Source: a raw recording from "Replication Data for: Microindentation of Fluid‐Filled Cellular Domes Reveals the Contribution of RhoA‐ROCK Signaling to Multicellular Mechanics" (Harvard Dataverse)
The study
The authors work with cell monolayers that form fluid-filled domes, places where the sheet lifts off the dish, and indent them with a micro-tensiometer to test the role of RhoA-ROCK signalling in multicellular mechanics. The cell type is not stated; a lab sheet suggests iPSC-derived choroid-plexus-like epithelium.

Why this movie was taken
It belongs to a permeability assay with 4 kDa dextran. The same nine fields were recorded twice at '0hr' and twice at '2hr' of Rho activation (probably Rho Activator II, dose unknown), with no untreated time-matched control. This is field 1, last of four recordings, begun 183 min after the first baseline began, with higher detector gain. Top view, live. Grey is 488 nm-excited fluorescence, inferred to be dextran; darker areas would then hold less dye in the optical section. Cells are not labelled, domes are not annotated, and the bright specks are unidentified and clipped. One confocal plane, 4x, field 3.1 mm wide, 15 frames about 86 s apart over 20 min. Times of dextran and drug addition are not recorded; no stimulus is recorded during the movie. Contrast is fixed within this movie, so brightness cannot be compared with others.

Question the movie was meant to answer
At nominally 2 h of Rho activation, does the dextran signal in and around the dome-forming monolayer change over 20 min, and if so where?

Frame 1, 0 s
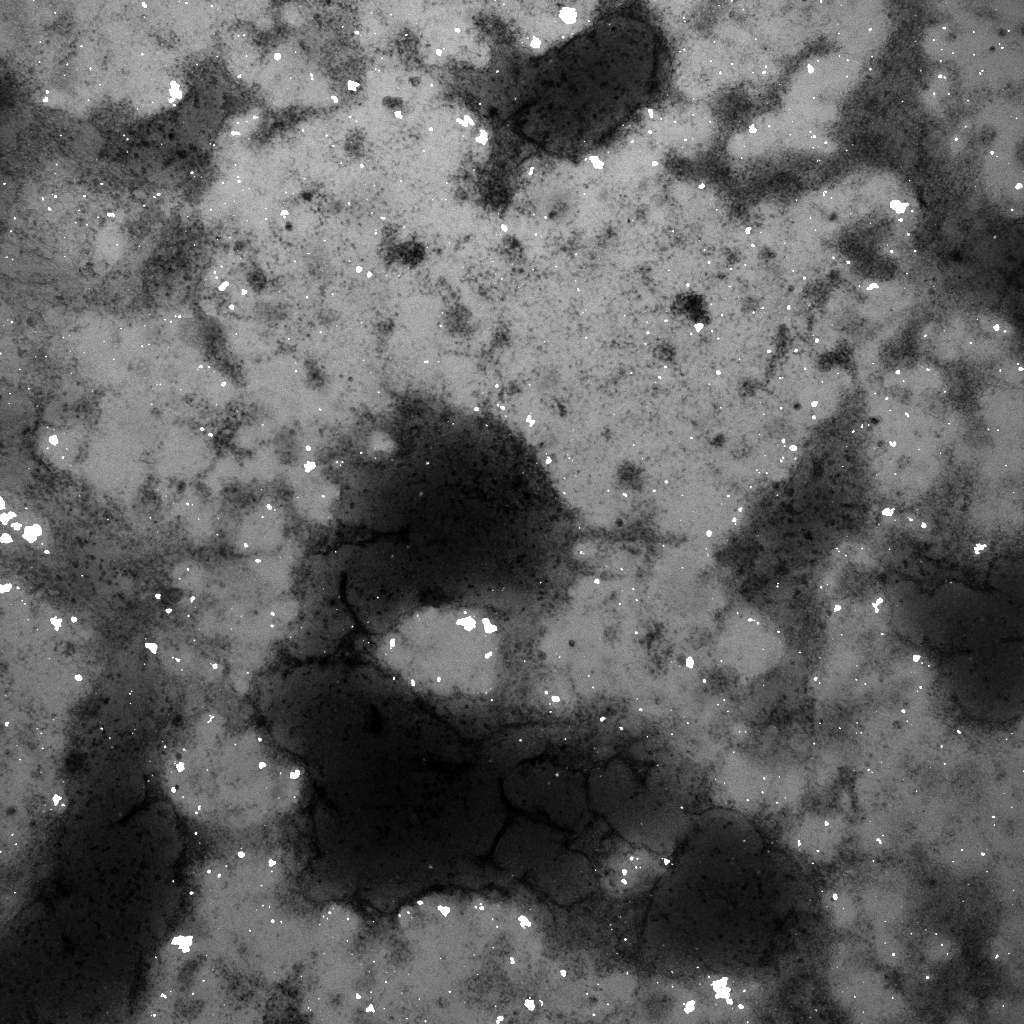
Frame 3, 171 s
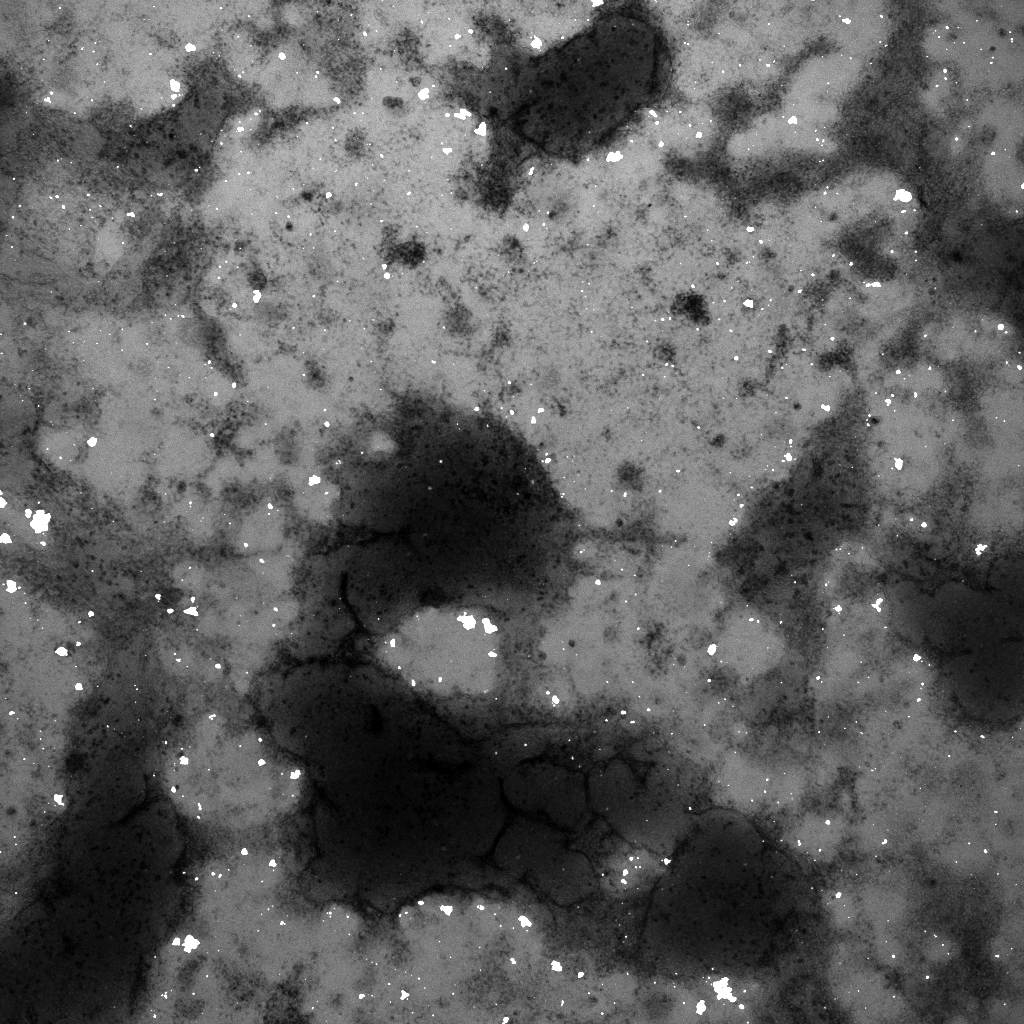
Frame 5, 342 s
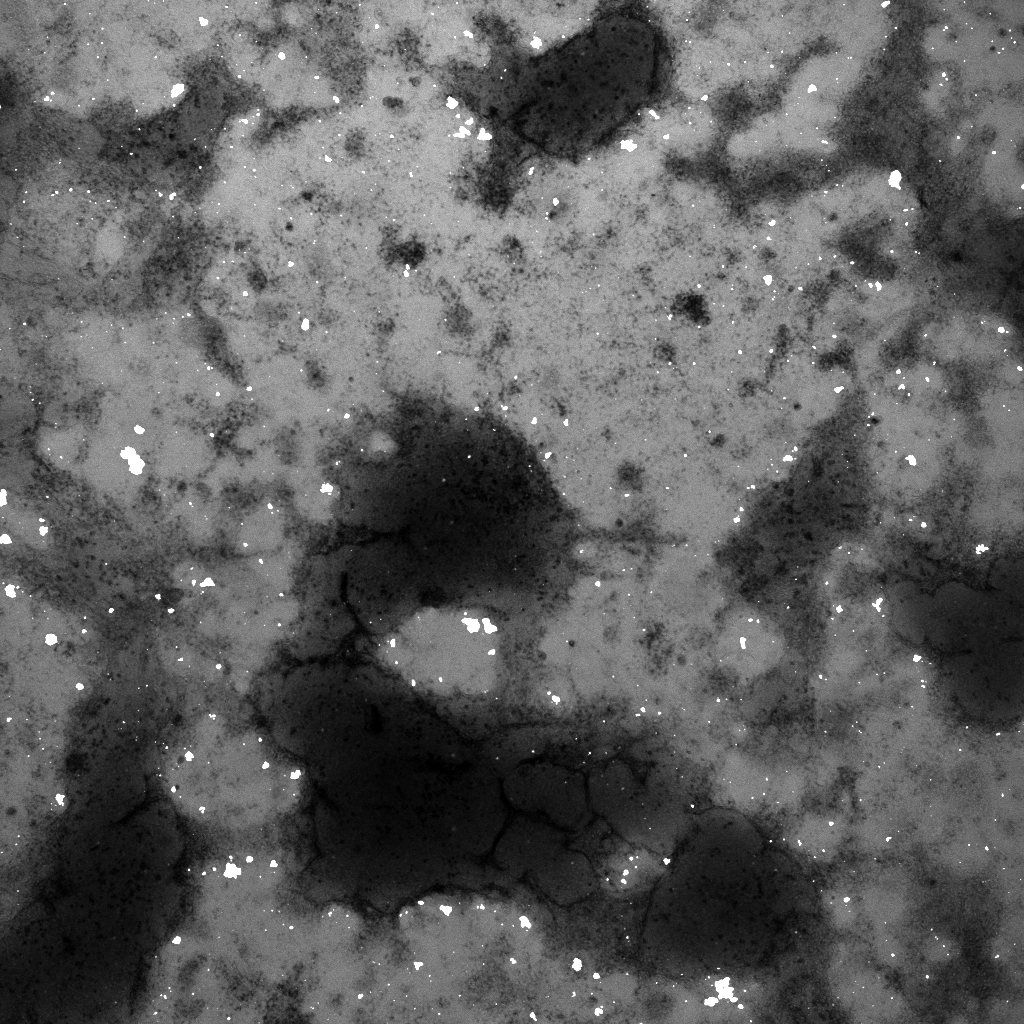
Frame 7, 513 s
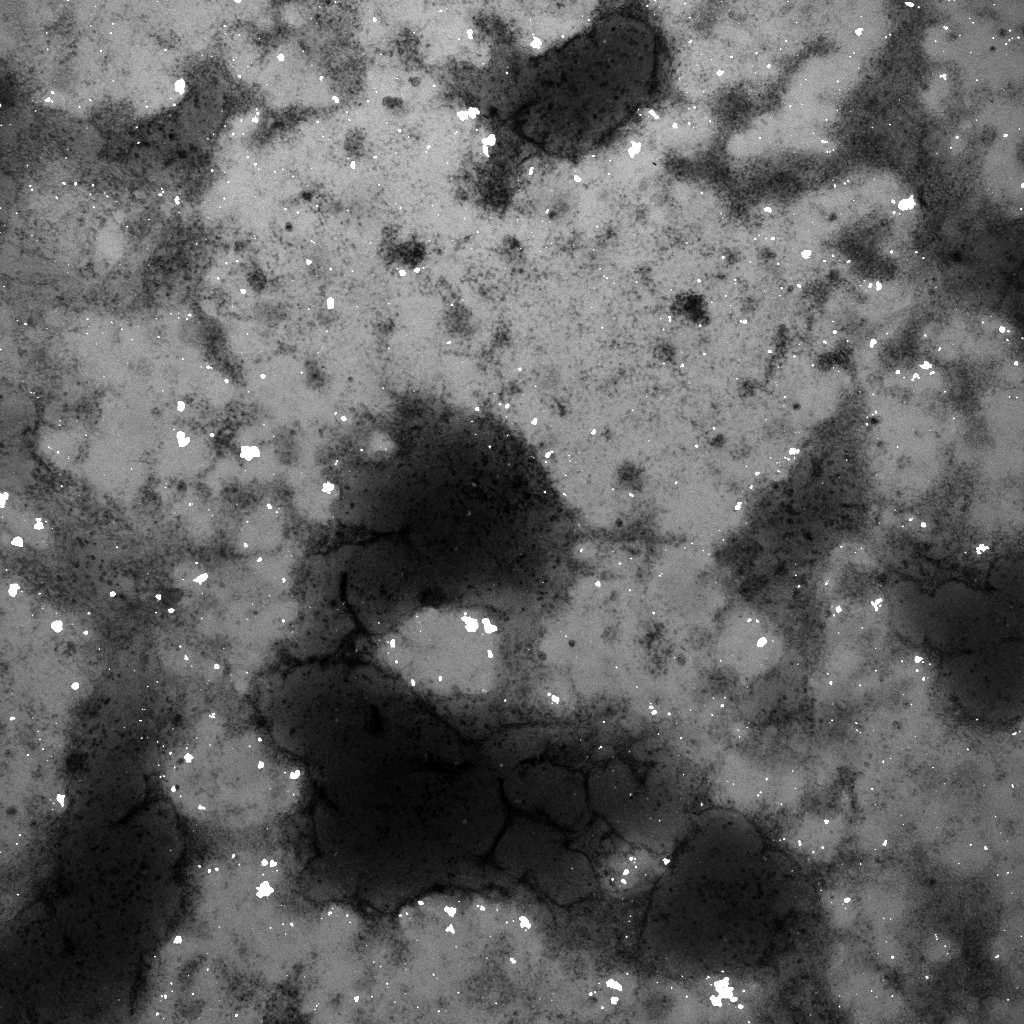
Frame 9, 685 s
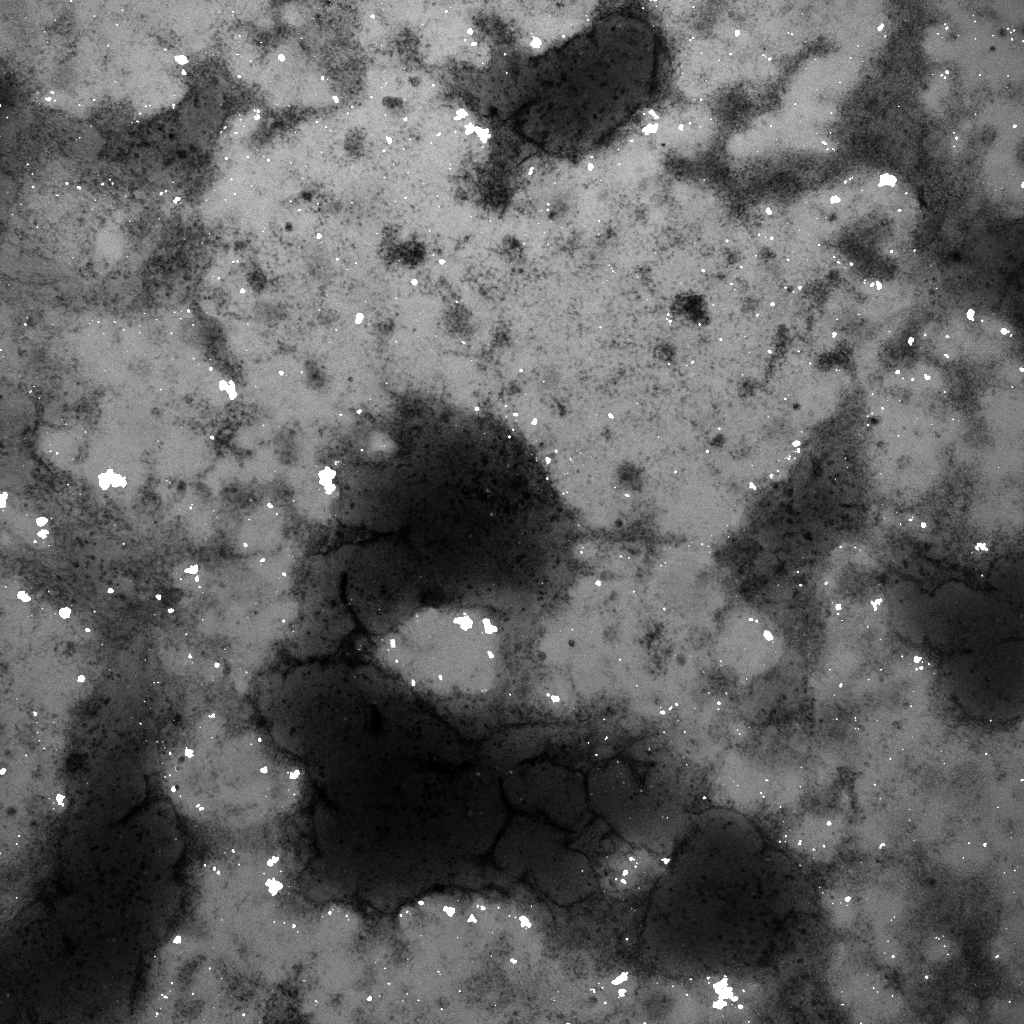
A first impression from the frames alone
Neighbouring dye-poor regions brighten at different rates. The interiors stay dark but brighten steadily against the bath, by about 15% in the oval and lower central regions and 5% in the upper central one (measurements in the notes). If the signal is dextran in lumens, each dome has its own permeability or its own volume-to-surface ratio, so field-averaged permeability would hide this. Caution: a percentage gain in a dark region can come from a small absolute rise, so scattered light or focus drift could produce part of it. There is no time-matched control, so nothing ties this to RhoA activation.

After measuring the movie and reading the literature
Neighbouring cell domes brighten unevenly with dye
In a sheet of cultured cells with fluid-filled blisters, 3 of the 5 blister areas that could be compared with equally dark tissue in the main movie brightened faster than that tissue, and some areas changed rate between recordings, but the first reader's 15% against 5% comparison comes mostly from dividing small changes by very dark values.

What could not be tested comes first: no z-stack, dome height, black level or untreated control exists. Dye entry, dome flattening and a RhoA effect therefore cannot be separated fully.

Domes are blisters where an epithelial sheet traps fluid. With dextran outside, a sealed dome should stay dark and a leaking one brighten. The first reader saw about 15% gain in the oval and lower central regions and 5% in the upper one. These percentages are in the pixels, but the grouping fails: lower-left and upper cores gain 1.97 and 1.82 grey levels, and the first is merely darker. Grey tissue brightens too.

Comparing absolute rise with non-dome patches of equal brightness removes the denominator. Of 10 dome areas, 5 have such patches; 3 of these 5 (oval and two tiles of one lower dome) exceed every patch and 2 do not. The cores the reader compared are too dark to test.

In field 2, late run, 3 of 6 testable areas exceed all references, one of them with two references only; at 0 h none of 5 does. Two lumens of similar starting brightness rise by 0.028 and 0.017, while a dark debris wedge falls by 0.005. Against this, pleats and a tissue patch there rise by 0.020 and 0.025, and that patch rose at 0 h as well. Dome rims stay within 0.4 px, so they do not retract sideways; sinking roofs remain possible.

Rates also change between runs. In run 3 the upper core rose 0.0132 per 10 min and tile B not at all; in the main movie these are 0.0042 and 0.0140. Of 4 areas testable in both runs, 3 changed status relative to tissue. One display scale cannot do that; refocusing between runs might. It argues against a fixed permeability for each dome and would suit transient leaks, which is inference.

Could processing have made it? There is no projection: each frame is one plane. But the 4x section is thick and mixes bath, roof and lumen, the movie is 2x2 binned and rescaled to 8 bits with specks clipped, and each run has its own scale. Scaling can distort percentages and between-run sizes, not unequal rises at equal brightness in one run; the thick section could.

The paper itself was not readable; its record has no per-dome data. Transient, local macromolecule leaks are known in flat epithelia (PMC8305272) and domes are known to swell and shrink (PMC10690596). What is left as new is the dome-by-dome comparison, in two fields, cause untested.

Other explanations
1. Dark-denominator percentages: for the reader's lower-left vs upper contrast about 80% (raw +1.97 vs +1.82). Does not touch the matched-brightness excess.
2. Haze or defocus: explains the shared rise here (tissue +0.014; bath fine contrast falls 3%) and the seam and halo rises. Against as sole cause: falling wedge and stable sharpness in field 2, excess at equal brightness. About 25% as sole cause. The wedge is one hand-picked object; a second dark blob rose +0.004.
3. Dome flattening: thick 4x section would hold more bath as the roof sinks. Areas below 0.35 shrink 7% (field 2 lower-left) and 19% (oval) but this is mostly brightening, since the half-height rim is still (<=0.4 px). Height untested. About 25% as main cause of the excess.
4. Focus or gain change between runs as the cause of the changed rates: not testable; about 40% for that claim.
5. Gain drift within a movie: common to the field, removed by the bath ratio; under 5%.
6. Lateral drift and specks: shifts <=0.45 px; strict speck mask left the result; under 5%.
7. Dye taken up by cells: rising pleats and tissue allow it; lumens rise more than pleats in field 2. About 15%.

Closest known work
Nearest, PMC8305272 (opened at passages), The Epithelial Cell Leak Pathway: reviews Richter et al. and Stephenson et al., where macromolecules cross MDCK, Caco-2 and HT-29/B6 layers or frog embryo at few, transient sites (30 min or less; 5 min or less) that change place, and RhoA activation raises leak in MDCK II. Same: patchy, time-varying passage. Differs: no dome lumens. The originals were not opened.
PMC10690596 (opened at passages): dome tension varies between domes; domes swell and shrink slowly, contraction presumed to follow local loss of integrity. Same: dome-to-dome variation. Differs: mechanics; no per-dome dextran result in the passages read.
PMC12963463 (opened at passages): cell-type differences in dye entry in mouse gut, fixed tissue.
PMC9079111, PMC3339854 (not opened; search entries): permeability assays in 3D cultures.
Left as new: comparing dextran rise between neighbouring domes over time, and its change between runs. Not found in 10 searches, which is not exhaustive.

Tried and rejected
Pedestal from gain jumps: intercepts +2 to -22, not usable; offsets 0-20 tested for field 1, offset 5 for the field 2 matched test.
Bridging run 3 to run 4 by patches: residual sd 0.026, oval +0.028, not significant.
Run 2 baseline: lighting change on the left, 4 frames, unusable.
Seam versus lumen: masks disagree (seam above lumen in a check, blob below).
Threshold area as a test of flattening: confounded by brightening, replaced by half-height rim position.
Single-speck blob inside the field 2 dome, +0.060, n=27: speck contamination, dropped.
Run 3 oval: 1 reference at offset 5, so not counted, though its slope is 0.0190+-0.0015.
0 h versus later in field 2: lower-left 0.0036+-0.0011 then 0.0188+-0.0004 per 10 min; cannot be credited to the drug, as time, gain and possibly focus differ.

